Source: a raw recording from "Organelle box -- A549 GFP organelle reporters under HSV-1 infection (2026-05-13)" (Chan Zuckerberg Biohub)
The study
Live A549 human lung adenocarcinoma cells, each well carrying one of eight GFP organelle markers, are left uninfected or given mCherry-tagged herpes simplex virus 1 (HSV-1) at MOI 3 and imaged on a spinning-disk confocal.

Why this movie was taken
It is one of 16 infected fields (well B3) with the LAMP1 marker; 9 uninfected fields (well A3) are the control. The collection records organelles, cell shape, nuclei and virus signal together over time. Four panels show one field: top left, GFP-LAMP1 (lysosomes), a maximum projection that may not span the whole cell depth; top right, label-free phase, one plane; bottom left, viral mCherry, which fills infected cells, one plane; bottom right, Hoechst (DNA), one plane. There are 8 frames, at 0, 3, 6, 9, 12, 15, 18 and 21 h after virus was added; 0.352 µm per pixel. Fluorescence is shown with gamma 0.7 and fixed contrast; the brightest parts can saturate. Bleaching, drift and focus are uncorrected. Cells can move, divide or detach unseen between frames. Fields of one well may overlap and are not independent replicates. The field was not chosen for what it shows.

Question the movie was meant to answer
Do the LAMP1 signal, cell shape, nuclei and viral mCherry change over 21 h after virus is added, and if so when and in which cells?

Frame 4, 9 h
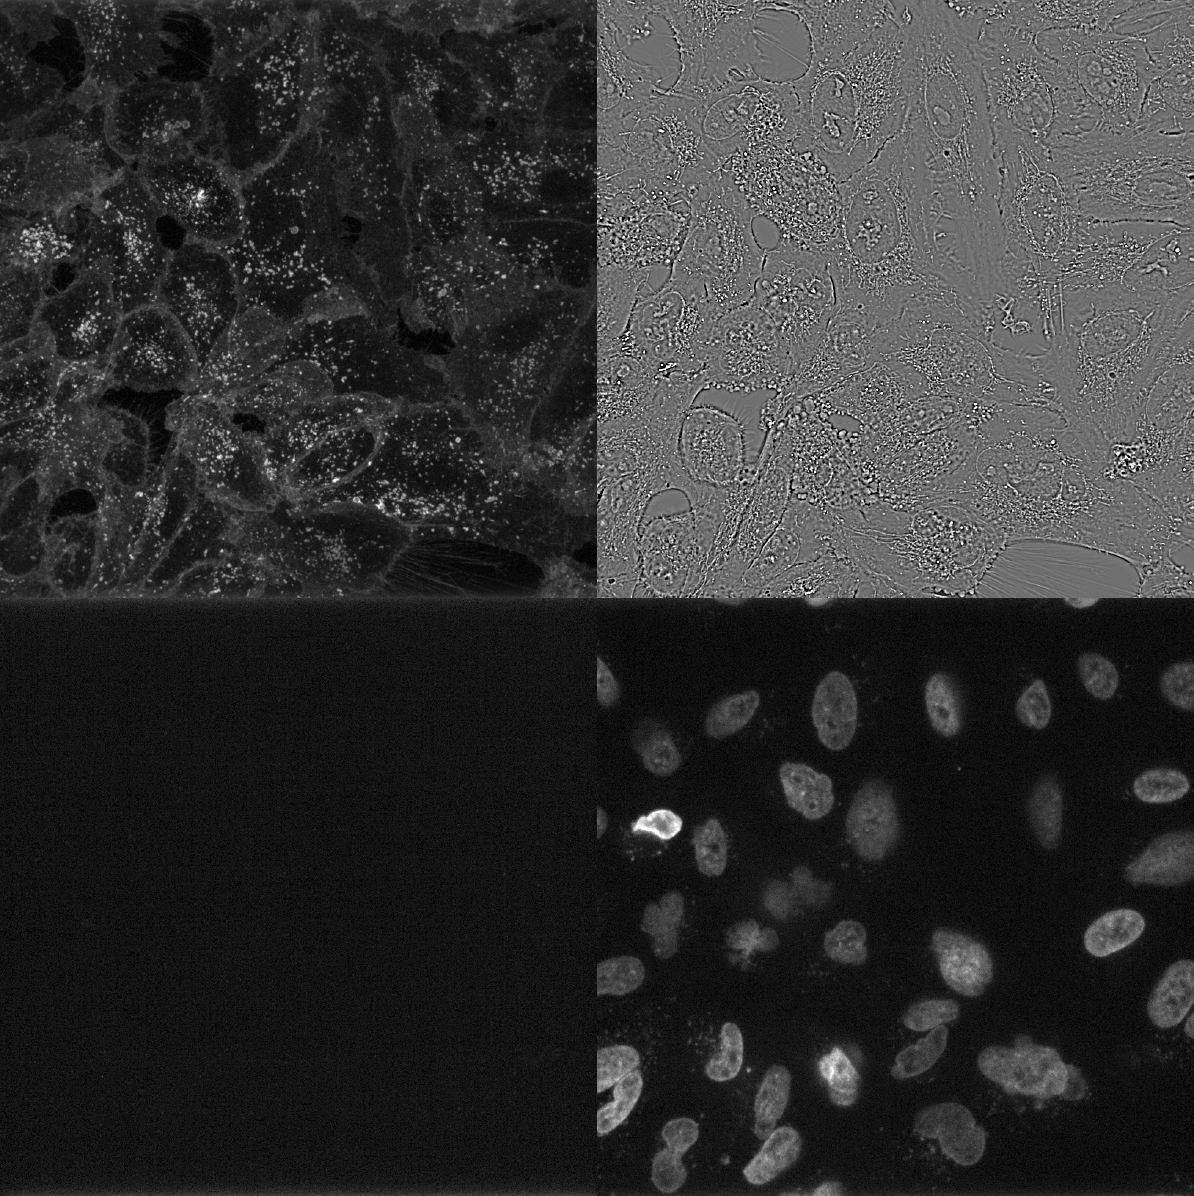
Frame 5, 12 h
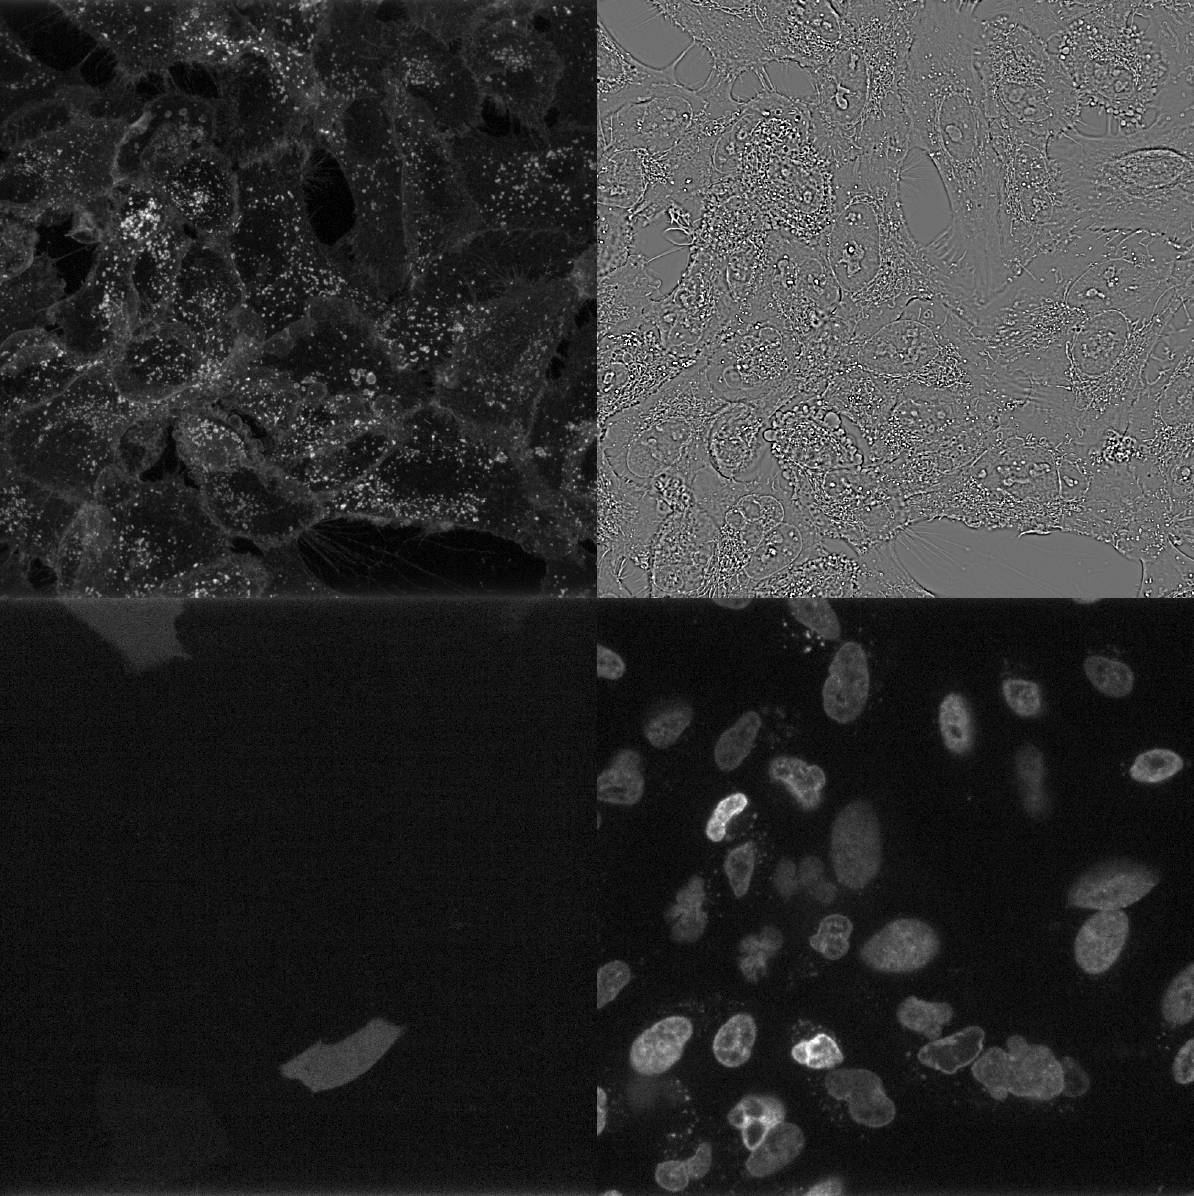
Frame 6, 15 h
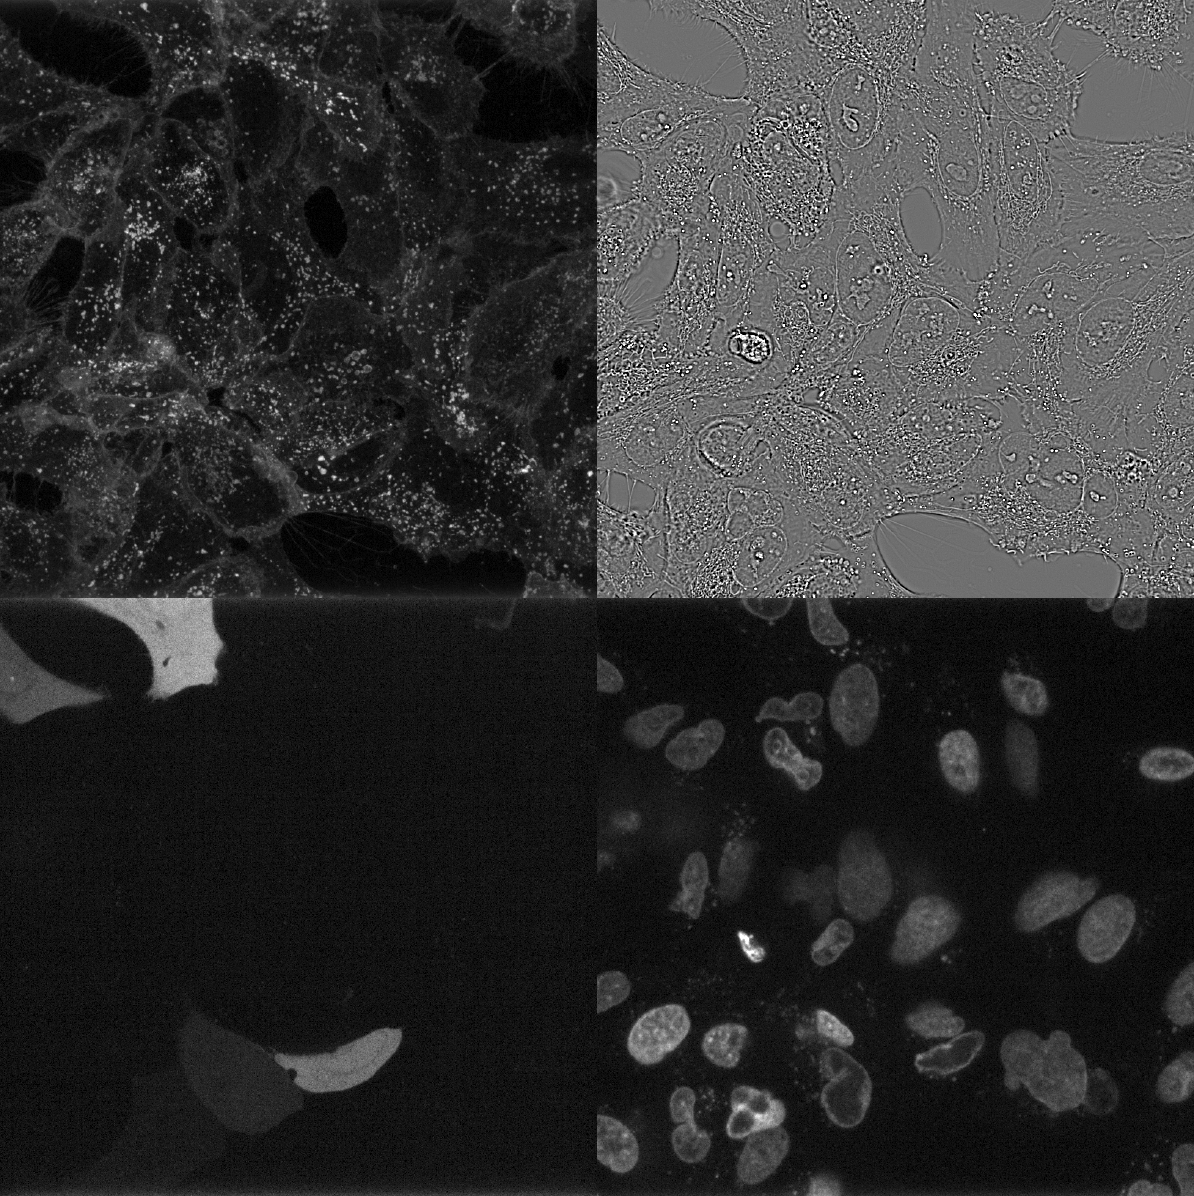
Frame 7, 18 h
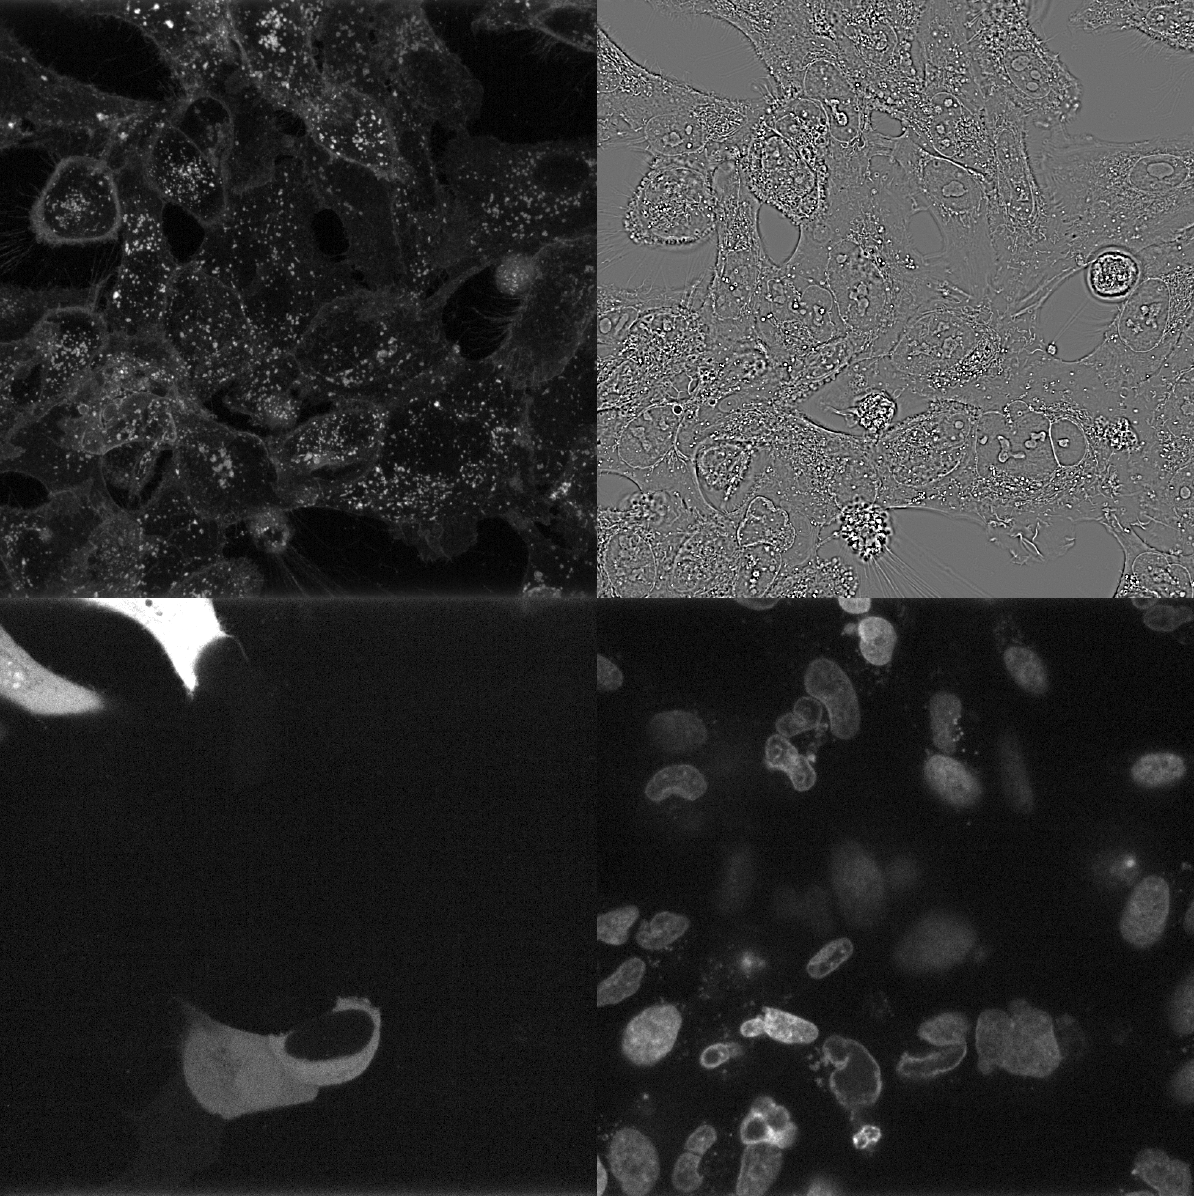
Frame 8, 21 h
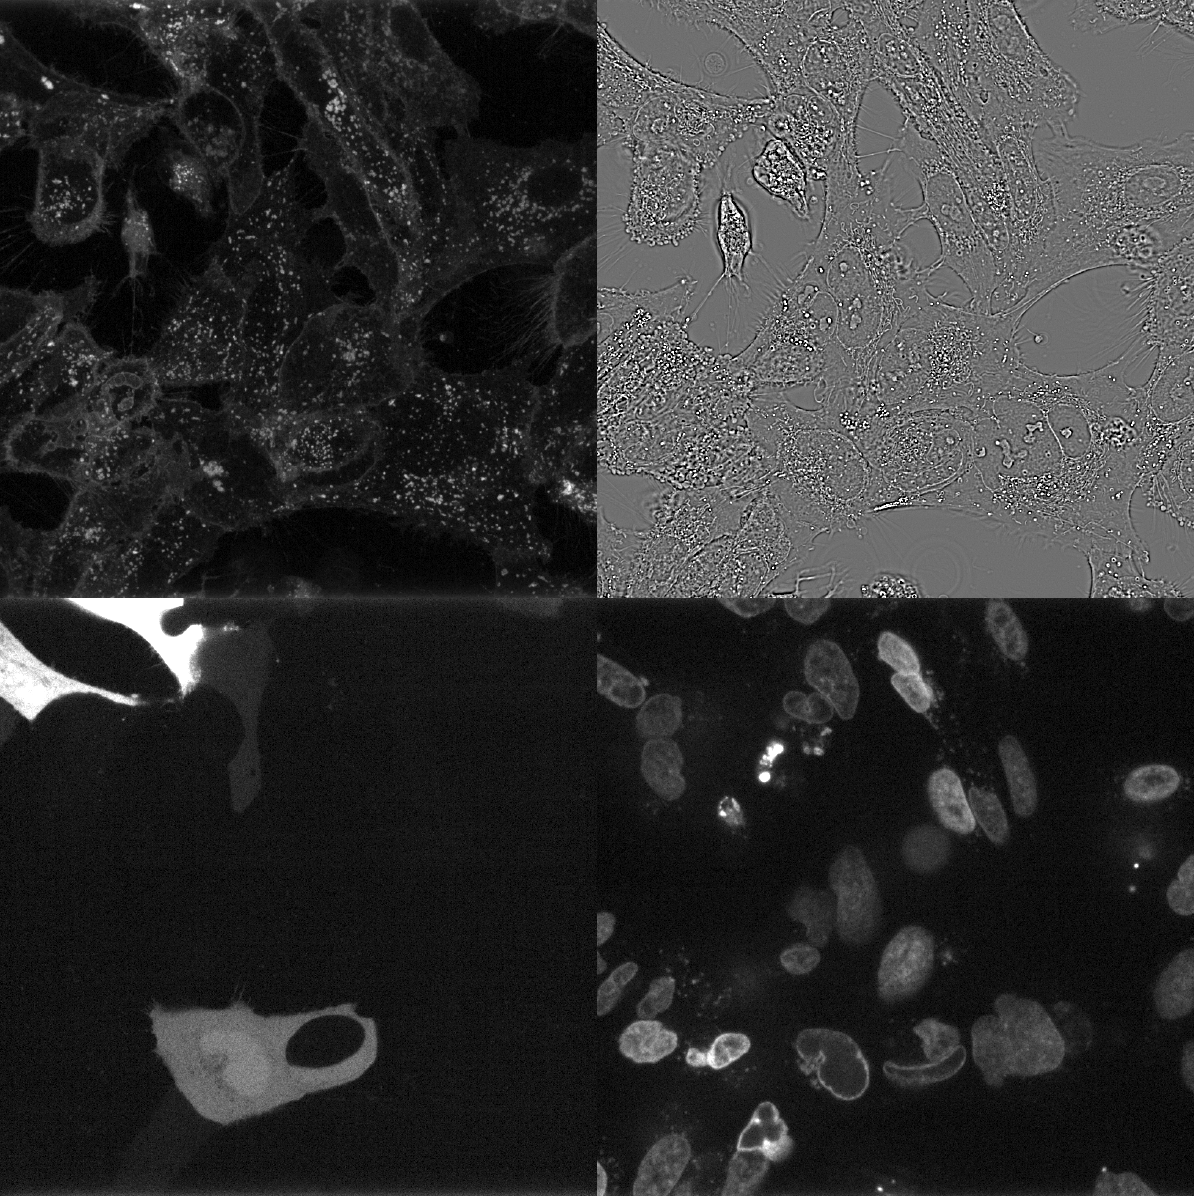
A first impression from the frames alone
An infected cell closes from a crescent into a ring around an mCherry-negative, nucleus-containing neighbour. Seen: the gap-side cell is a crescent at 15 h and a closed mCherry ring at 18 and 21 h. The enclosed area excludes mCherry but contains LAMP1 puncta and a separate nucleus, and the ring cell's own nucleus is bent. Inference: the infected cell has wrapped, engulfed or been invaded by a negative cell (entosis-like cell-in-cell), or the negative cell lies over or under it. If enclosed, the negative cell would have nearly all its surface against an infected cell and still lack detectable reporter for at least 3 h.

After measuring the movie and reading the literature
Infected cells close around an unlabelled living neighbour
In one place, and only at the last time point, virus-labelled lung cells ringed a neighbour showing no virus signal on all sides in the imaged slice, but the film cannot tell whether the neighbour was swallowed or merely surrounded.

The tests that would settle this cannot be run here: whether the inner cell is sealed needs z-sections or an impermeant dye, and whether infection matters needs uninfected cells with a cytoplasmic label. What follows is one event.

At 9 h two nuclei lie side by side in a crowded patch of A549 cells. One belongs to a cell that is mCherry-positive by 12 h and whose Hoechst becomes a bright rim, as is usual when viral replication fills a nucleus (established knowledge). The neighbour never shows mCherry. Over 15, 18 and 21 h mCherry is met in 42%, 76% and 100% of directions from the neighbour's centre, and the infected nucleus becomes a thin crescent. The enclosed area holds a nucleus and LAMP1 puncta (12.5 per 1,000 px against 4.6 in the ring), with mCherry near background, 0.030 against 0.025 outside. It is a cell, not a gap.

Two parts of the first reading are corrected. The ring is open at the upper left at 18 h, so closure rests on one frame. And a second infected cell borders the crescent on the left. The brightness step between them is gone near the junction at 21 h, which suggests fusion, as some HSV-1 strains cause. But the crescent did not dim as mixing alone would predict, and a bright LAMP1 band persists, so I put fusion at about 35%.

Was the neighbour swallowed? Entosis in adherent cells gives a rounded inner cell in a large vacuole and a crescent outer nucleus. Only the crescent is clear. The hole stays oval and about 350-360 µm2, with no obvious vacuole. I favour lateral wrapping (about 55%), over layering (about 23%) and cell-in-cell (about 20%).

Could the display have produced it? Projection cannot make the mCherry ring, since mCherry is one plane; but that one plane can make a bowl or perforated sheet look like a ring. LAMP1 is a projection, so puncta in the hole could lie above or below it. The 3 h spacing hides how it closed. Saturation does not explain the hole.

A full ring was seen in 1 of 4 infected movies, against about 98 mCherry-negative nuclei at 21 h (approximate). One other field has two partial notches. Two uninfected fields cannot be tested this way.

The enclosed cell's lack of mCherry does not show resistance: most cells in the well are negative and full enclosure spans one frame. The record reports no findings and searches found no such case. The archive's LAMP1 z-stack is the next test.

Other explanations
1. True cell-in-cell (entosis or engulfment), about 20%. For: full ring, crescent outer nucleus, LAMP1 mean peak just outside the hole edge (0.098), puncta confined to the hole. Against: no rounding, no obvious vacuole, stable area, one closed frame, mCherry in one plane; LAMP1 also marks ordinary cell borders.
2. Negative cell over, under or pushed into a perforated or thinned infected sheet, about 23%. For: dense, partly layered culture; single planes. Against: sharp hole, core within ~2% of ring signal of background (out-of-plane infected cytoplasm would be largely rejected by a confocal, so this only weakly excludes it).
3. Vacuole or cell-free gap, about 2%. Against: nucleus and LAMP1 inside; the field's real gap (7,650 px) has Hoechst fraction 0 and LAMP1 mean 9, versus 0.35 and 40 in the hole.
Separate question, fusion of the two infected cells by 21 h: about 35%. For: the step vanishes near the junction. Against: the crescent did not dim (0.272 to 0.282) while the left cell rose (0.033, 0.167, 0.214), and a left-right difference remains in these boxes, although the left box may include the cell edge; a bright LAMP1 band remains near x=275-290. The left cell was already rising.

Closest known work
PMC5624876 (opened, passages), nearest: entosis in adherent A431 and MCF7 at 1.5-2%; inner cell rounded in a large vacuole, outer nucleus crescent-shaped. Same: crescent outer nucleus, adherent tumour cells. Differs: no virus; here no rounding or clear vacuole. Left as new: only that the surrounding cells express HSV-1 reporter and the surrounded one does not, in one event. PMC5505699 (opened, passages): mitosis-driven entosis among adherent cells, no virus; here no division seen at closure, though frames are 3 h apart. PMC10675736 (opened, passages): strain-dependent HSV-1 syncytia in Vero cells, relevant to possible fusion; no rings round negative cells in the passages read. PMC10907354 (not opened, abstract only): entosis review, crescent outer nucleus. Searches for HSV or other virus-infected cells enclosing negative cells gave no match in the titles and openings returned.

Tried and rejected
Closed ring at 18 h: rejected. Vacuole or gap: rejected. Whole-field phase correlation gave inconsistent shifts, so nuclei were followed by eye. The hole finder finds the 21 h ring and the gap but misses open arcs. A per-nucleus enclosure screen FAILED its positive control: it missed the 21 h ring, probably because the touching nuclei merged, so its other hits are not used and its absence of hits is not evidence; it also called one positive nucleus in an uninfected field at 15 and 18 h. Only its approximate cell counts are used.

